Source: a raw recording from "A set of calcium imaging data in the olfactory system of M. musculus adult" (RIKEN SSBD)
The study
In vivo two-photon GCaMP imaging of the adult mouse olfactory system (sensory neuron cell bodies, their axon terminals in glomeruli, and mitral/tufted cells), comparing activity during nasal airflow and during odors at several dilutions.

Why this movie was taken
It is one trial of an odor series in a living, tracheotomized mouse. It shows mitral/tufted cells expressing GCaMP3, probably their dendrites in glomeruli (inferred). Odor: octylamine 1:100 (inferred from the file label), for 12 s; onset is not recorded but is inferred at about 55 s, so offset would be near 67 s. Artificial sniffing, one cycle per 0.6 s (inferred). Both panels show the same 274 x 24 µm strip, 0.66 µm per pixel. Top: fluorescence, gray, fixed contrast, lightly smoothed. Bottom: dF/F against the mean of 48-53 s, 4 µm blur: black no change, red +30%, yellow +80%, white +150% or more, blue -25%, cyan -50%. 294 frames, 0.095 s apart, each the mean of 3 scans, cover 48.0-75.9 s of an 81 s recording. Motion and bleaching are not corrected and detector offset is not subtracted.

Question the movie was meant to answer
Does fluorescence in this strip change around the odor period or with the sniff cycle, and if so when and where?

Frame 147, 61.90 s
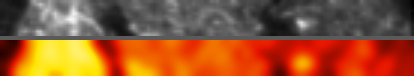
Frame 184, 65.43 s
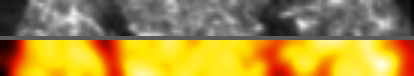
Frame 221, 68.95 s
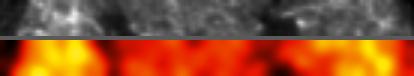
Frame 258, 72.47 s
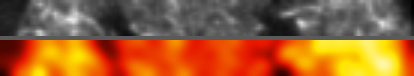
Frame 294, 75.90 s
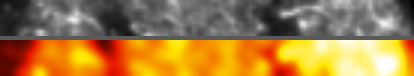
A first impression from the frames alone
Output activity grows for more than 7 s after the exposure should have ended. After the shared drop near 67.4 s, the third climbs from about +50% to about +118% and the middle from about +33% to +64%, while the first eases to about +53%. Each sniff renews the calcium signal, so slow GCaMP3 decay cannot explain a rise. The third ends near or above its odor-period level. Possible causes are an off-response, release from inhibition, amine leaving mucus or tubing slowly, or sensory neurons recovering from block as concentration falls. Plain washout predicts falling activity. The notes find the same late ranking in three repeat trials, but no blank was compared.

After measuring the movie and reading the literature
Smell signals regrow after the odor stops
In four of four repeat recordings of one strip of mouse olfactory bulb, signals in two of three odor-processing units dipped when a 12-second octylamine exposure should have ended, then regrew for about five seconds or more, peaking about a tenth of a second or more later in each artificial sniff, for a reason not yet tested.

What is missing comes first. No odor record, blank, other odor or sensory-axon movie exists here, and all four movies show one strip, presumably in one animal. The cause is therefore untested.

When octylamine arrives, the first presumed glomerulus fires at once and slowly declines. The third gives a burst, falls nearly silent within three seconds, then recovers while odor should still be present. The middle one rises gradually. At about 67 s all three drop. The drop follows onset by 12.2 s in four of four trials, although onset varies by half a second, so it very probably marks the end of delivery.

The first reader's claim then holds for the main trial: the third climbs from about +53% to +117%, the middle from +32% to +64%, and the first ends near +57%. From 69 to 72.6 s the third and middle rise in four of four trials, and the third exceeds its late-odor level in four of four. But growth to the end is not general: after 72.6 s both fall in trials 7 and 10. The excerpt stops at 75.9 of 81 s, so a later decline in trials 6 and 8 is unseen.

A further result is the timing. At the drop the middle and third glomeruli begin to peak about 150 and 110 ms later in the 0.6 s sniff, while the first does not shift. The change is complete within one cycle and appears in peaks and troughs as well; averaging three scans does not create it in a simulation. Movement, clipping and focus do not explain the trends. So the late activity is neither indicator decay nor the odor response simply resuming.

I favor retained octylamine at lower concentration with recovery from overdrive, at about 40%. The silenced third glomerulus, the later firing and the eventual fall in two trials fit. Several measurements do not: recovery begins before offset; during odor the third's recovery came with earlier firing, but afterwards timing stays fixed; a falling concentration might be expected to delay it progressively; and the first glomerulus does not shift. The third's late phase is also near its own weak phase at 57.5-60 s (within about 60 ms, amplitude only 2-3%), so the step may partly be a return to it. A circuit off-response or released inhibition is nearly as likely (30%).

The nearest opened paper, PMC4219419, reports slowly rising and off-responding mitral cells; OFF glomerular responses are in PMC3578271. The one-cycle phase delay with regrowth at fixed phase is what I did not find, but neither the likely source paper nor the 'odor afterimage' paper could be opened.

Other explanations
1. Off-response or release from lateral inhibition in the bulb (about 30%). For: opposite trends between glomeruli; phase delay in two of three; fixed phase while amplitude grows; off-responses are known in mitral cells. Against: the first glomerulus changes little from 69 to 72.6 s (trial 7: +0.4±2.5 %/s) while the third rises; strong sniff locking needs continuing rhythmic input.
2. Persistent afterdischarge or 'odor afterimage' (about 12%). For: all three stay active. Against: it grows and is renewed each sniff. Could contribute.
3. Odor continues, with a valve or flow transient (about 12%). For: no odor record; the first glomerulus dips briefly, then resumes in the same phase. Against: lasting phase delay in middle and third in 4 of 4.
4. Altered gain to plain airflow (about 5%). For: no blank. Against: the third followed airflow by only 1-2% before odor; the middle fires about 150 ms or more later than its airflow phase in every trial.
5. Decay, drift, focus, bleaching or display (about 1%). Against: opposite trends, 4 of 4 trials; a simulated fixed-phase drive with decay and the same 3-scan averaging gives -0.4 ms apparent shift.

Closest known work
Nearest opened: PMC4219419 (passages). Same: mitral cells with responses that rise during long odors, and occasional off-responses. Differs: single cells; the passages read describe no sniff-phase step at offset and no regrowth above the odor-period level.
PMC3578271 (passages). Same: 2% of glomerular regions and 3% of juxtaglomerular cells have OFF responses, verified by varying duration. Differs: transient, other cell types.
PMC8059884 (passages). Same: slow rises and slow returns of glutamate input to mitral/tufted cells after offset. Differs: decay, not growth. It cites Patterson 2013 ('odor afterimage'; PMC3761593 not open) and Matsumoto 2009 (persistent discharge; not opened).
PMC6397952 (passages). Same: mitral/tufted cells respond to concentration decrements. Differs: single-sniff scale.
PMC3610170 (passages): offset responses can come from sniff bursts. Here the 0.6 s rhythm is constant.
PMC8369031, PMC4672005, PMC8474650, PMC5517565, PMC7335155: no match in the passages read.
Left as possibly new: the one-cycle phase delay at offset combined with regrowth in fixed phase, in one strip.

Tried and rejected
Growth for more than 7 s as a general rule: fails in trials 7 and 10. Drift, clipping, repeated frames, focus. Sniff-clock jump as cause of the relative phase shift: first glomerulus unshifted. Waveform change or frame averaging as cause: peaks and troughs agree, simulation gives -0.4 ms; steepest-rise times are noisier (60-220 ms). Spread of light between third and middle: phases differ. Threshold-crossing offset time: premature in trial 8 (66.85 s), so steepest fall was used.

